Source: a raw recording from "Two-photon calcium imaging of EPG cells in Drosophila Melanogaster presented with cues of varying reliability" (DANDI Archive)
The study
The authors image EPG neurons, the head-direction (compass) cells of the Drosophila central complex, while head-fixed flies walk on an air-supported ball with visual and/or wind cues. They ask how cue reliability shapes the head-direction signal, and how cues are combined and learned.

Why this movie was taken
It is one of many recordings, not chosen for what it shows. Adult female, fly 66 (60D05/GCaMP7f); GCaMP7f brightens with calcium. A bright stripe rotated in open loop, independent of the fly's turns; its speed, direction and position are not in the file. The protocerebral bridge, a row of glomeruli in which each half maps the full circle of directions, runs across the frame. Top: fluorescence, mean of 12 planes. Bottom: rise above each pixel's 20th percentile in this clip; leftover brain movement also shows there. 138 frames, about 0.22 s apart (two volumes averaged), 0 to 29.88 s; smoothed, rigid in-plane motion correction, fixed contrast, no stated bleaching correction. The view may be rotated or mirrored; scale not recorded. Cumulative heading (degrees): 0 at 0 s, -54 at 4 s, 19 at 7 s, -207 at 10 s, -120 at 12 s, -311 at 15 to 17 s, -359 to -360 at 23 to 25 s, -434 at 27 s.

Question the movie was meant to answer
Where in the bridge is EPG activity, and how, if at all, does it change over time while the stripe rotates and the fly turns?

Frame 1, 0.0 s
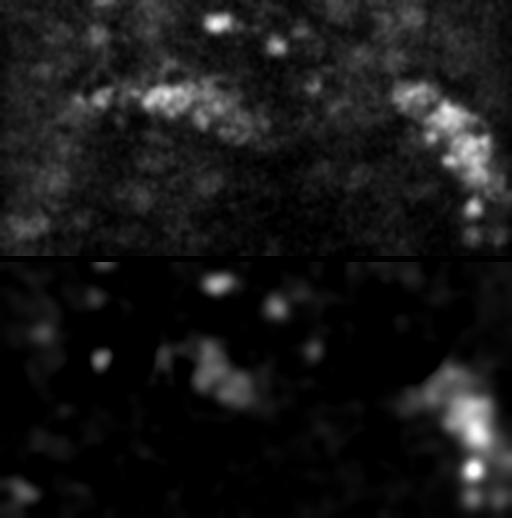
EPG neurons are the fly's compass cells. From earlier work, each has dendrites in one wedge of the ring-shaped ellipsoid body and sends an axon to one glomerulus of the protocerebral bridge. Recurrent excitation and broad inhibition, partly through other central complex cell types, confine activity to one bump on the ring. Because EPGs from neighbouring wedges project to opposite halves of the bridge, that bump appears there as two, one per half. Self-motion signals shift the bump as the fly turns, while visual ring neurons can anchor it to a cue. Here the stripe rotates regardless of the fly's turns, so the two sources can conflict, and the question is what the bump follows.

At the start, EPG calcium is raised in both halves: strongly toward the lateral end of one and more weakly toward the midline in the other. This offset fits paired copies of one bump, since the two maps run in the same direction along the bridge. Other glomeruli show raw GCaMP7f signal but little rise, so they are near their own low level, and their brightness may largely reflect sensor amount or neurite density. The round spots off the bridge are probably EPG cell bodies or neurites. One frame cannot say which cue sets the position.

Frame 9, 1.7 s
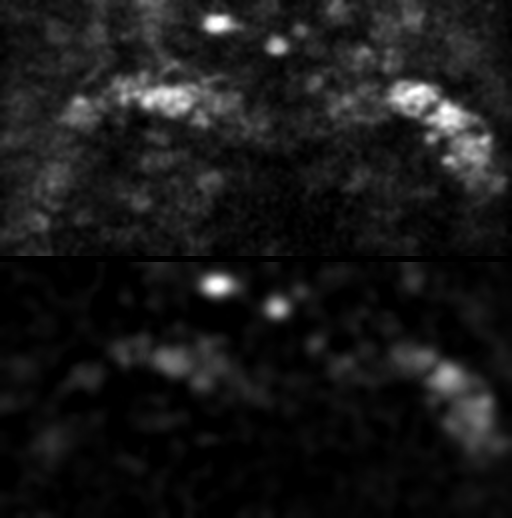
The EPG bump holds its place for about a second, then starts to move. Until 1.1 s the same glomeruli stay active, near the midline in one half (the first half, from here on) and at the lateral end of the other (the second half). By 1.5 to 1.7 s calcium falls there and rises in neighbours, laterally in the first half and medially in the second. Both copies thus shift the same way along the bridge, as expected if one bump is moving around the ring; other work likens this parallel motion to windshield wipers (PMC5440168).

The rise is now weaker and more spread out. Probably calcium and GCaMP7f are still decaying in glomeruli the bump is leaving while new ones recruit; weaker EPG drive is also possible, and the bottom panel understates activity in often-active glomeruli. Heading rises only 31° in the first 2 s, less than one glomerulus at about 45° each (PMC9477501), but the stripe moves too, so the driver is unresolved.

A correction: the spots beyond the bridge's lateral end at 0 s vanished by 0.2 s, so they probably reflect brain movement, unlike the two persistent spots near the midline.

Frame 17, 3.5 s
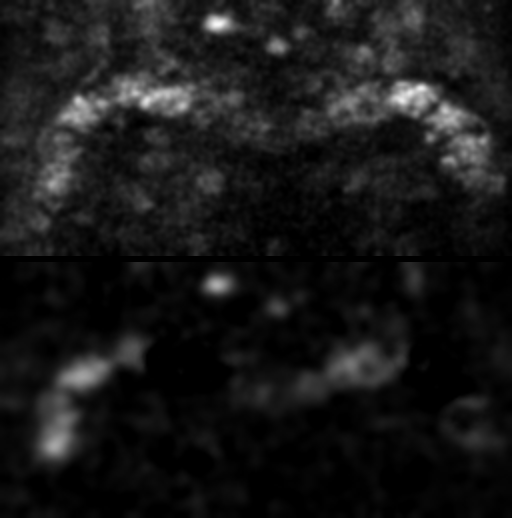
The bump continues along the bridge and then regains strength in a new position. From 1.7 to 2.6 s the EPG rise fades while it shifts laterally in the first half and medially in the second, the direction it started in. At 2.8 s faint activity appears at the opposite ends, beside the midline in the first half and lateral in the second. Because each half is a full circle, those ends are neighbours on the ring of the glomeruli just active, so the bump probably crossed the seam.

By 3.3 to 3.5 s calcium climbs strongly in the first half's lateral glomeruli, matched by a weaker rise in the second half's medial ones. The simplest reading is a short step back across the seam rather than nearly a full lap, though the weak signal makes the path uncertain. Renewed drive as the bump settles could explain the recovery. Heading rises until 2 s and then falls 60° by 3 s, so a turn could have contributed to the step back; the stripe remains an alternative.

The two midline spots also dim, consistent with neurons tuned to the directions being left.

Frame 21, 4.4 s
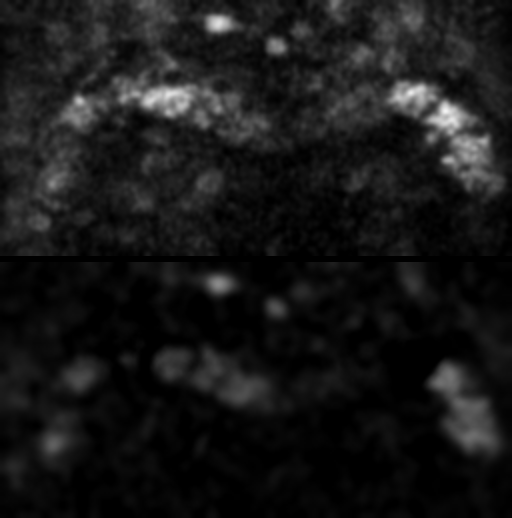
The EPG bump crosses the map's seam and returns close to where it was at 0 s. At 3.7 s calcium peaks at the extreme lateral end of the first half, while in the second half the rise spreads toward the midline. Between 3.9 and 4.4 s these glomeruli dim as the wrap-around partners rise: midline-side ones in the first half, lateral ones in the second. Both copies keep moving the same way along the bridge, as one bump crossing the seam should. The first half's lateral glow is probably decaying calcium and GCaMP7f.

This is the direction seen from 1.7 to 2.6 s, so apart from the brief reversal the bump has probably gone about once around the ring. Listed heading only rises 31° and then falls 85° by 4 s, so turning alone fits poorly unless larger turns went unlisted; stripe-driven input is plausible but unproven. The midline spots change too little here to show whether they follow the crossing.

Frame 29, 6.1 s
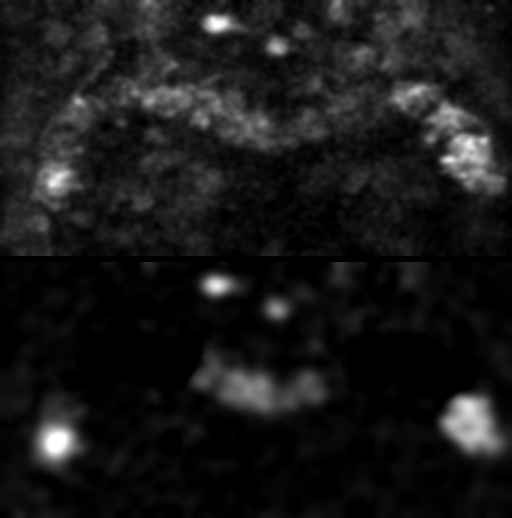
The EPG bump moves on, then reverses. By 5.0 s both copies have continued in the starting direction to mid-half glomeruli, laterally in the first half and medially in the second. There calcium is higher and more compact, as expected if local excitation strengthens as the bump settles. It holds until 5.2 s, then goes back. By 5.9 s the mid-half glomeruli have dimmed, and activity is strong at both outer ends of the bridge with a weaker band spanning the midline. These glomeruli are neighbours on the ring, so this is probably one bump straddling the seam, not extra bumps. It stays there at 6.1 s.

Heading rises 70° between 4 and 5 s, then falls 35° by 6 s, so the fly's turns reverse together with the bump. The bump moves more than these turns predict, about two glomeruli out and nearly three back. In another fly, with the stripe in closed loop, the bump also moved in the starting direction when listed heading rose, so turning probably contributes here. A stripe rotating steadily one way would not by itself explain the reversal.

The midline spots dim as the bump leaves the seam and brighten with its return, supporting direction tuning.

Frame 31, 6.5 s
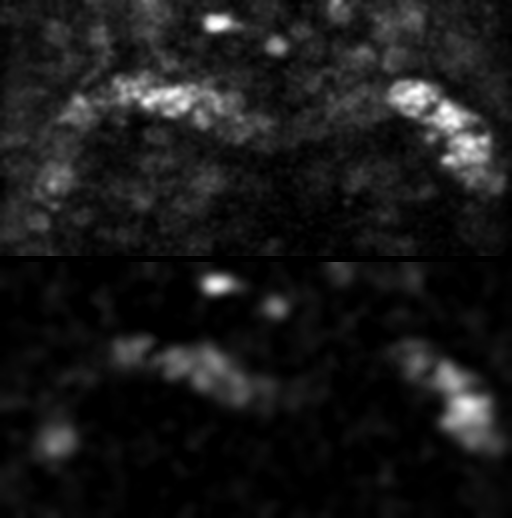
The EPG bump leaves the seam and moves back toward the middle of each half, resuming its starting direction after the brief reversal. From 6.1 to 6.5 s calcium falls at the lateral end of the first half and in the second half's midline glomeruli, the pair on one side of the seam. Meanwhile activity spreads laterally from the midline in the first half and medially from the lateral end of the second, so both copies shift the same way. This supports one bump straddling the seam at 6.1 s. Raw fluorescence climbs clearly in the mid-half glomeruli, though the rise map understates it because they are often active. The broad profile probably mixes new recruitment with slowly decaying calcium and GCaMP7f.

Heading, which fell from 5 to 6 s, rises again by 38° between 6 and 7 s, so this move again has the sense expected from turning; renewed stripe drive could add to it. The midline spots stay bright, perhaps because their calcium clears more slowly.

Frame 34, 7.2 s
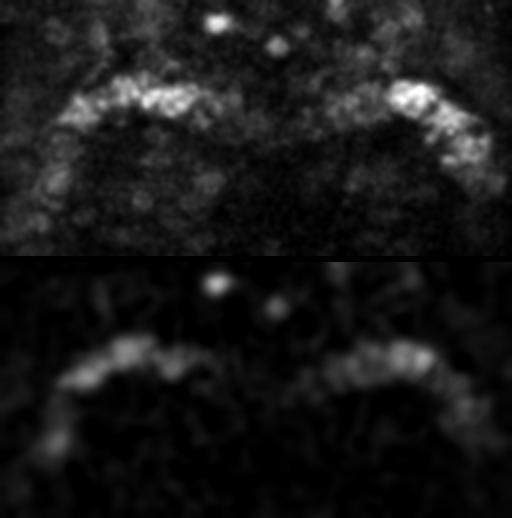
The EPG bump keeps moving around the ring without another reversal, confirming that it has resumed its starting direction. From 6.5 to 7.2 s the second half's lateral glomeruli lose calcium while its mid-half glomeruli become the peak and those nearer the midline start to rise. In the first half, calcium drops beside the midline and climbs in mid-to-lateral glomeruli. The matching shifts, of probably about two glomeruli, pass between neighbours, as expected if local excitation recruits the next EPGs while inhibition silences those behind.

The rise is again lower and broader in transit, although mid-half raw fluorescence stays strong. The first half's lateral end fades until 6.8 s and then levels off at a weak glow, so lingering calcium there may overlap the arriving band.

Heading rises 38° from 6 to 7 s, less than one glomerulus. Turning has the sense seen with the moves since 4 s, but probably needs help from the stripe or another drive to carry the bump this far. Both midline spots now dim, fitting the delayed calcium clearance suggested earlier.

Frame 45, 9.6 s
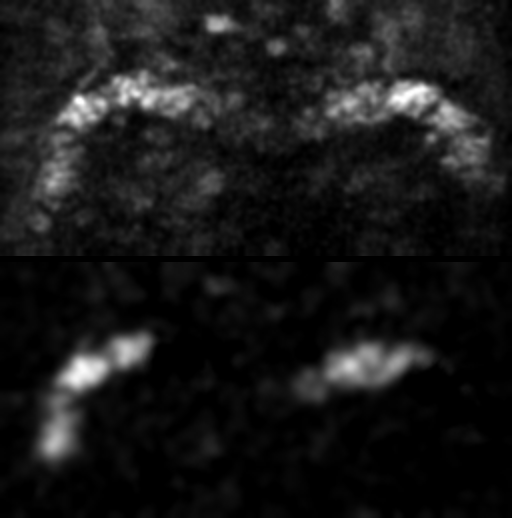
The EPG bump finishes its move, hesitates, and then strengthens at its new position. By 7.6 to 8.1 s both copies have gone a little further in the starting direction, to lateral-to-mid glomeruli of the first half and medial-to-mid ones of the second, while the glomeruli behind them dim. At 8.3 to 8.7 s the glomeruli just left, medial in the first half and lateral in the second, are briefly reactivated. By 9.6 s they are quiet, and calcium is high in the new position, extending to the first half's lateral end. Local excitation has probably reinforced a nearly stationary bump while inhibition quiets the rest; the flicker shows that the older position could still compete.

Heading falls 72° from 7 to 8 s and another 94° by 9 s. Turns of that sign went with movement the opposite way between 4 and 6 s, yet the bump moves slightly on and then holds. The stripe, or another input, is probably counteracting self-motion, though its position is unknown.

The midline spots fade almost completely in the rise map, probably because the bump has left the seam directions they prefer.

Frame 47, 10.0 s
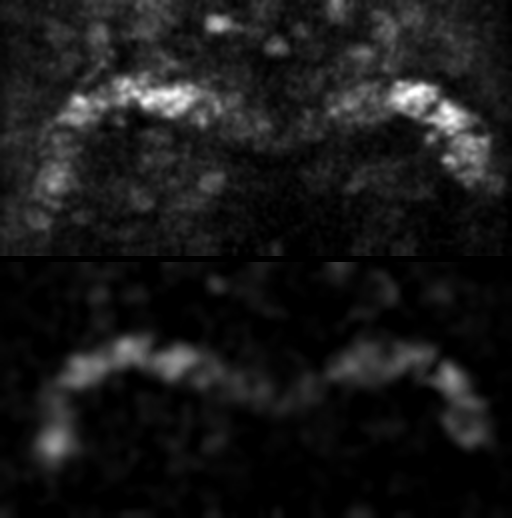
The EPG bump leaves its holding position and its activity spreads over much of the bridge. By 9.8 s calcium falls in the first half's lateral-to-mid glomeruli and in the second half's medial-to-mid ones, while the glomeruli that had gone quiet rise. By 10.0 s the first half's mid-to-medial glomeruli and the second half's lateral ones are clearly stronger. This suggests that both copies are turning back, medially in the first half and laterally in the second, which is opposite to the starting direction and is called advance from here.

The bridge's total rise barely drops as the peaks fall, so calcium is being redistributed, not simply lost. Brief loosening of inhibition could let a new position compete with the old, and decaying calcium and GCaMP7f would add to the trail, notably at the first half's lateral end. A weak band also crosses the midline, so a move the other way through the seam cannot be excluded while no single peak stands out.

Heading falls 60° from 9 to 10 s. That sign went with movement in the advance direction earlier, so a turn could be pushing the bump, but stripe drive would look the same.

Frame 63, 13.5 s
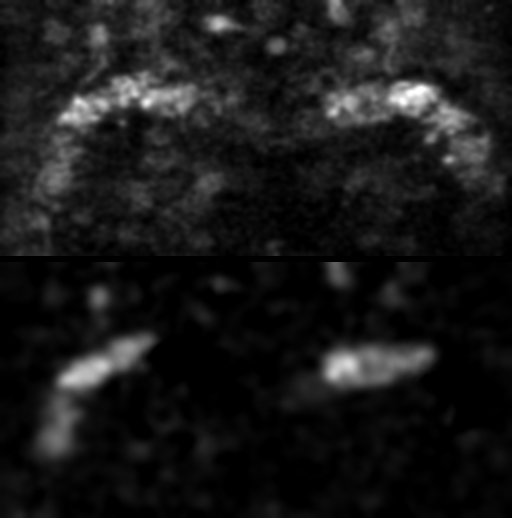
The EPG bump swings to the seam side, back to mid-half, toward the seam again, and then settles on its far side. At 10.3 to 10.5 s activity peaks in the first half's medial glomeruli and the second half's lateral ones. By 10.9 to 11.1 s it tightens around the middle of each half and the second half's lateral end goes quiet. That end is recruited again from 11.6 s and is the peak by 12.2 s, with medial glomeruli in the first half. By 12.6 to 12.9 s these fade, leaving the first half's lateral glomeruli and the second half's medial ones. A forward crossing of the seam is likely, but each of these moves passes through broad, weak activity, so a jump between positions is possible. Activity flickers back toward the seam at 13.1 s, then calcium climbs through 13.5 s close to the 9.6 s position, probably as local excitation rebuilds the bump.

Heading rises 51° from 10 to 11 s and falls 65° from 12 to 13 s. The return to mid-half and the crossing have the senses that went with such turns earlier, but the advance from 11.3 to 12.0 s does not, because heading is still rising. Turning therefore explains only part of the path.

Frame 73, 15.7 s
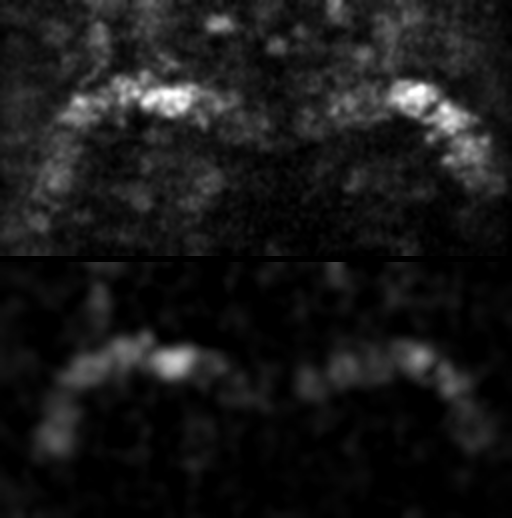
The EPG bump holds and strengthens for nearly two seconds, then advances quickly. From 13.5 to 15.0 s calcium builds, with a brief dip near 14.4 s, in the same lateral-to-mid glomeruli of the first half and medial-to-mid glomeruli of the second, extending slightly toward the midline. Local excitation and inhibition elsewhere probably sustain this. The bump weakens a little at 15.3 s. By 15.7 s the peak lies in more medial glomeruli of the first half and more lateral ones of the second, a matched shift of about two glomeruli in 0.4 s. Whether it slid or jumped is unclear. The weak rise across the old positions is probably decaying calcium and GCaMP7f.

This is good evidence that turning is not the only driver: the bump moves while listed heading stays at -311° from 15 to 17 s. Stripe-driven input is the likely cause, though its position is unknown and internal drift is possible. Conversely, heading falls 126° from 13 to 15 s, nearly three glomeruli if turning alone moved the bump, yet from 13.5 s the bump stays in place. It may have been held by the stripe and then released.

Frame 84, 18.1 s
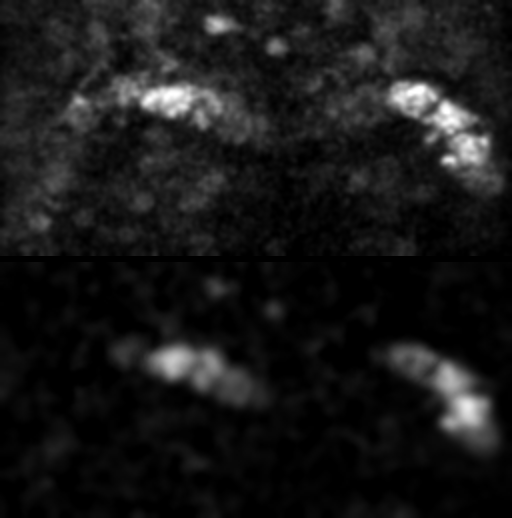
The EPG bump completes its advance, holds, slips back briefly, then returns stronger. By 16.1 s calcium concentrates in the second half's lateral glomeruli and the first half's medial ones, and most of the old positions quiet. At 16.6 s a weak rise reappears there while the peaks stay put. Decay cannot raise calcium again, so my explanation for the trail at 15.7 s was probably incomplete: trailing EPGs may be briefly reactivated, although brain movement could add to it.

At 17.2 to 17.7 s both copies spread back toward mid-half as the second half's lateral glomeruli dim. By 18.1 s those glomeruli are the peak again, activity reaches toward the midline in the first half, and the trailing side clears, probably as local excitation and inhibition sharpen the bump. The midline spots brighten faintly, consistent with seam-direction tuning.

The advance and initial hold fall within the listed flat heading, strengthening the case for stripe input or internal drift. The slip and return, about one glomerulus each way, come while heading falls only 19° from 17 to 18 s, so net turning explains little of them.

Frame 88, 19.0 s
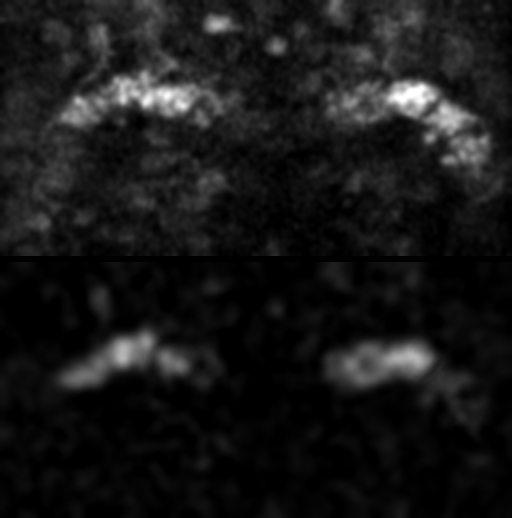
The EPG bump holds briefly, then gives up much of the ground it gained after 15 s and retreats part of the way to its 13.5 to 15.0 s position. Until 18.5 s calcium stays high in the second half's lateral glomeruli and the first half's mid-to-medial ones, with the outermost edges quieting. At 18.8 s these peaks weaken while medial glomeruli of the second half and lateral ones of the first begin to rise. By 19.0 s the new positions dominate, a matched backward shift of about two glomeruli in half a second. The first half's far lateral end, active at 13.5 to 15.0 s, stays quiet.

Old and new positions overlap, so one group of EPGs may win through recurrent excitation and inhibition as another is suppressed; a fast slide blurred by GCaMP7f decay would look similar. A forward seam crossing is less likely, because seam-side activity and the midline spots fade.

Heading falls only 7° from 18 to 19 s, so turning fits poorly unless a larger back-and-forth turn went unlisted. A stripe reversal or internal instability is possible.

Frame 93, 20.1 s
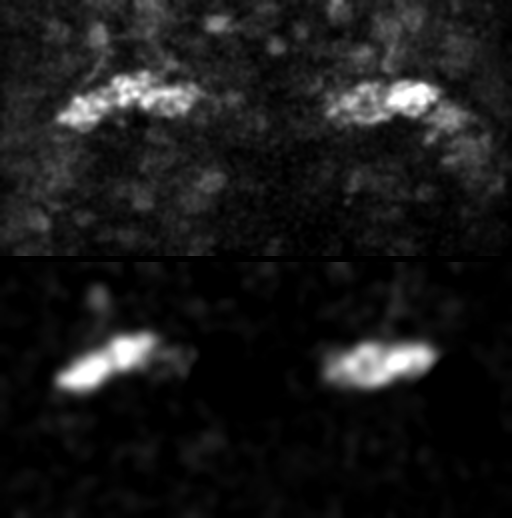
The EPG bump settles at the position it retreated to and strengthens there, in two phases. Until 19.4 s it is broad and moderate, with a weak remnant still in the first half's medial glomeruli and the second half's lateral ones. From 19.6 to 20.1 s calcium climbs steeply in the first half's lateral-to-mid glomeruli and the second half's medial-to-mid ones, while the second half's lateral end loses raw fluorescence. The first half's peak also spreads laterally, a small further retreat.

The flanks fall below their own low reference level as the peaks grow, which fits recurrent excitation strengthening the winning EPGs while broad inhibition suppresses the rest. GCaMP7f decay probably contributes, and stronger stripe input could also raise the bump.

A round spot beyond the first half brightens with the bump, and a thin process runs from it toward the bridge, so it is probably an EPG cell body tuned to this direction. The midline spots show no matching rise.

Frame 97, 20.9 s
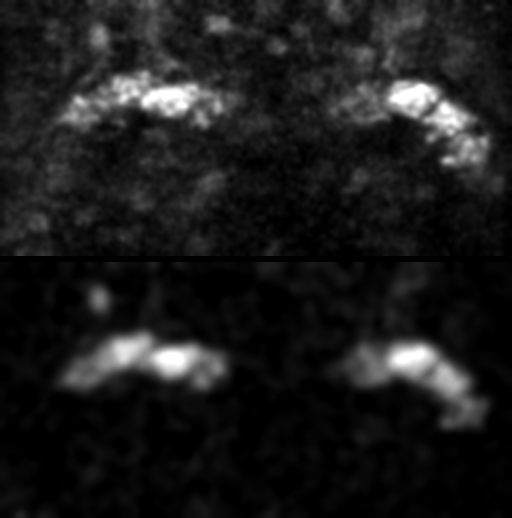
The EPG bump leaves the position where it had just strengthened and advances again, regaining part of the ground lost around 19.0 s. It holds until 20.3 s. From 20.5 s, calcium rises in the first half's medial glomeruli and the second half's lateral ones, while the first half's lateral end and the second half's medial glomeruli fade. By 20.9 s both copies have moved the same way, by roughly one to two glomeruli.

The mid-half glomeruli stay active as the leading side rises and the trailing side falls, so this looks more like a slide between neighbours than a jump. Local excitation probably recruits the leading EPGs, and decaying calcium and GCaMP7f broaden the rear. The probable EPG cell body stays bright as the lateral glomeruli dim, perhaps because somatic calcium clears slowly or because it is tuned nearer mid-half.

Listed heading is nearly flat here, -325° at 20 s and -327° at 21 s, so net turning does not explain this slide. Stripe input or internal drift is more likely, though a brief turn and counter-turn within the second would be missed.

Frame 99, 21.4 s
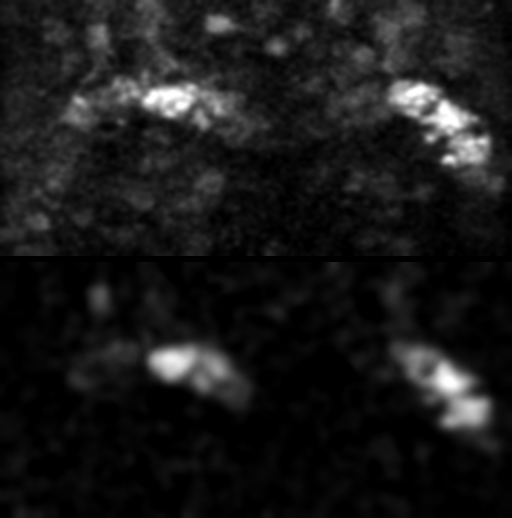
The EPG bump keeps advancing in the same direction and becomes more compact as its trailing side shuts off. At 21.2 s the lateral glomeruli of the first half and the medial ones of the second are fading, while the first half's medial glomeruli and the second half's lateral end gain calcium. By 21.4 s the trailing groups are almost quiet. The overlapping active groups support a slide of about one glomerulus.

Most of the trailing loss comes in the last quarter second, so GCaMP7f can clear quickly once EPG firing stops, probably under renewed inhibition. Earlier trails that lingered much longer therefore probably included some continued firing.

The probable EPG cell body dims while the first half's mid-half glomeruli stay bright, favouring lateral tuning with slow clearance over the mid-half tuning suggested at 20.9 s.

Since 20.3 s the bump has moved perhaps two to three glomeruli. Heading falls 62° between 21 and 22 s, in the sense that went with advance in earlier turns, so turning may help this later part. It cannot account for the start of the slide, when listed heading was flat.

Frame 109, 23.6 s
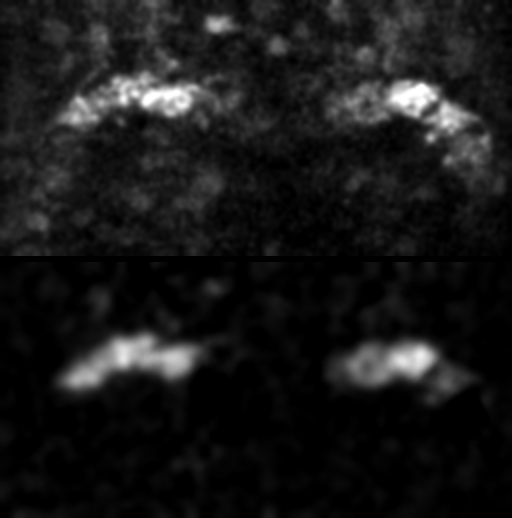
The EPG bump finishes its advance, holds near the seam, then gives the ground back. By 21.8 to 22.0 s calcium is concentrated at the second half's lateral end and in the first half's mid-to-medial glomeruli, with the trailing glomeruli quiet, as expected if inhibition sharpens a settled bump. From 22.5 s the second half's more medial glomeruli are re-recruited one after another as its lateral end weakens. The first half's lateral side follows, and by 23.6 s both copies have retreated by probably two to three glomeruli. The move begins as a gradual slide and is fastest after 23.1 s.

That fast phase falls within the flat heading listed from 23 to 25 s. Bump movement in both directions has now occurred without net turning, so steady one-way stripe drive fits poorly; a stripe reversal, competition between inputs or internal drift is possible.

A midline spot brightens near the seam and fades with the retreat, as its tuning predicts. The probable EPG cell body has barely responded, perhaps because somatic calcium lags.

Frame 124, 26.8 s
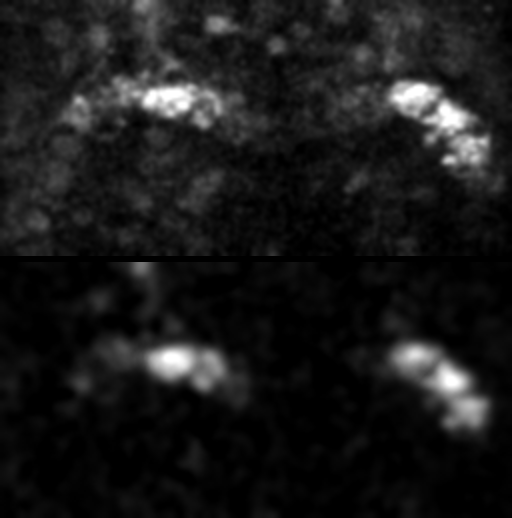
The EPG bump completes its retreat, holds, then reverses and advances again. By 24.6 s the first half's medial glomeruli and the second half's lateral ones are quiet, and calcium is concentrated on the opposite sides. There it strengthens through 25.3 s, probably through local excitation and surround inhibition. The first half's mid-to-medial glomeruli are re-recruited from 25.7 s and strong by 26.2 s, while the old ones stay active. By 26.8 s the trailing groups have nearly shut off, and both copies have shifted two to three glomeruli, fastest after 26.2 s.

Heading falls 74° from 25 to 27 s, worth under two glomeruli, so turning could drive much of this advance, with stripe input adding the rest. The end of the retreat still falls within flat heading, so turning cannot explain everything.

The probable EPG cell body brightens most at 24.6 to 25.3 s, then dims as lateral glomeruli quiet, supporting lateral tuning with somatic lag.

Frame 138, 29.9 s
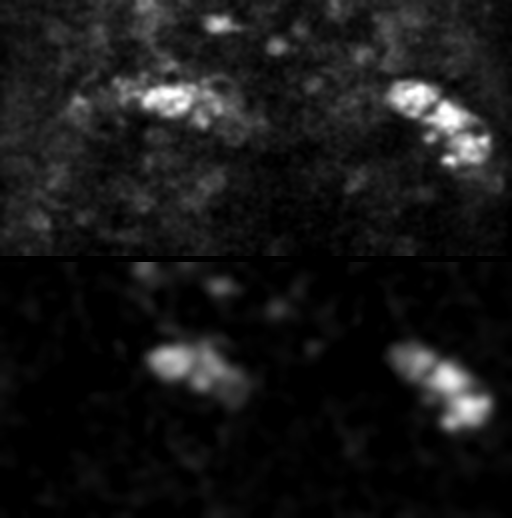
The EPG bump finishes its advance, holds near the seam for about a second and a half, then starts to slip back. By 27.3 s the second half's more medial glomerulus has quieted and its two lateral ones have strengthened, while the first half's active band extends medially. Both copies stay there through 28.8 s but weaken. By 29.4 s the second half's medial glomerulus is re-recruited, and by 29.9 s it is clearly active alongside its still-active neighbours, with the first half's mid-half glomeruli rising too. This retreat of up to one glomerulus looks like a slide, probably with local excitation recruiting adjacent EPGs.

The midline spots brighten from about 27 s, as the bump reaches the seam side, and are still bright at the end, fitting seam tuning with slow somatic clearance. The probable EPG cell body and its process fade.

No heading is listed after 27 s, so the cause of this slip is open. Over the clip, EPGs kept mostly one bump, copied in both halves, which moved back and forth, sometimes during flat listed heading. Turning alone therefore fits poorly; stripe input is plausible but unproven.

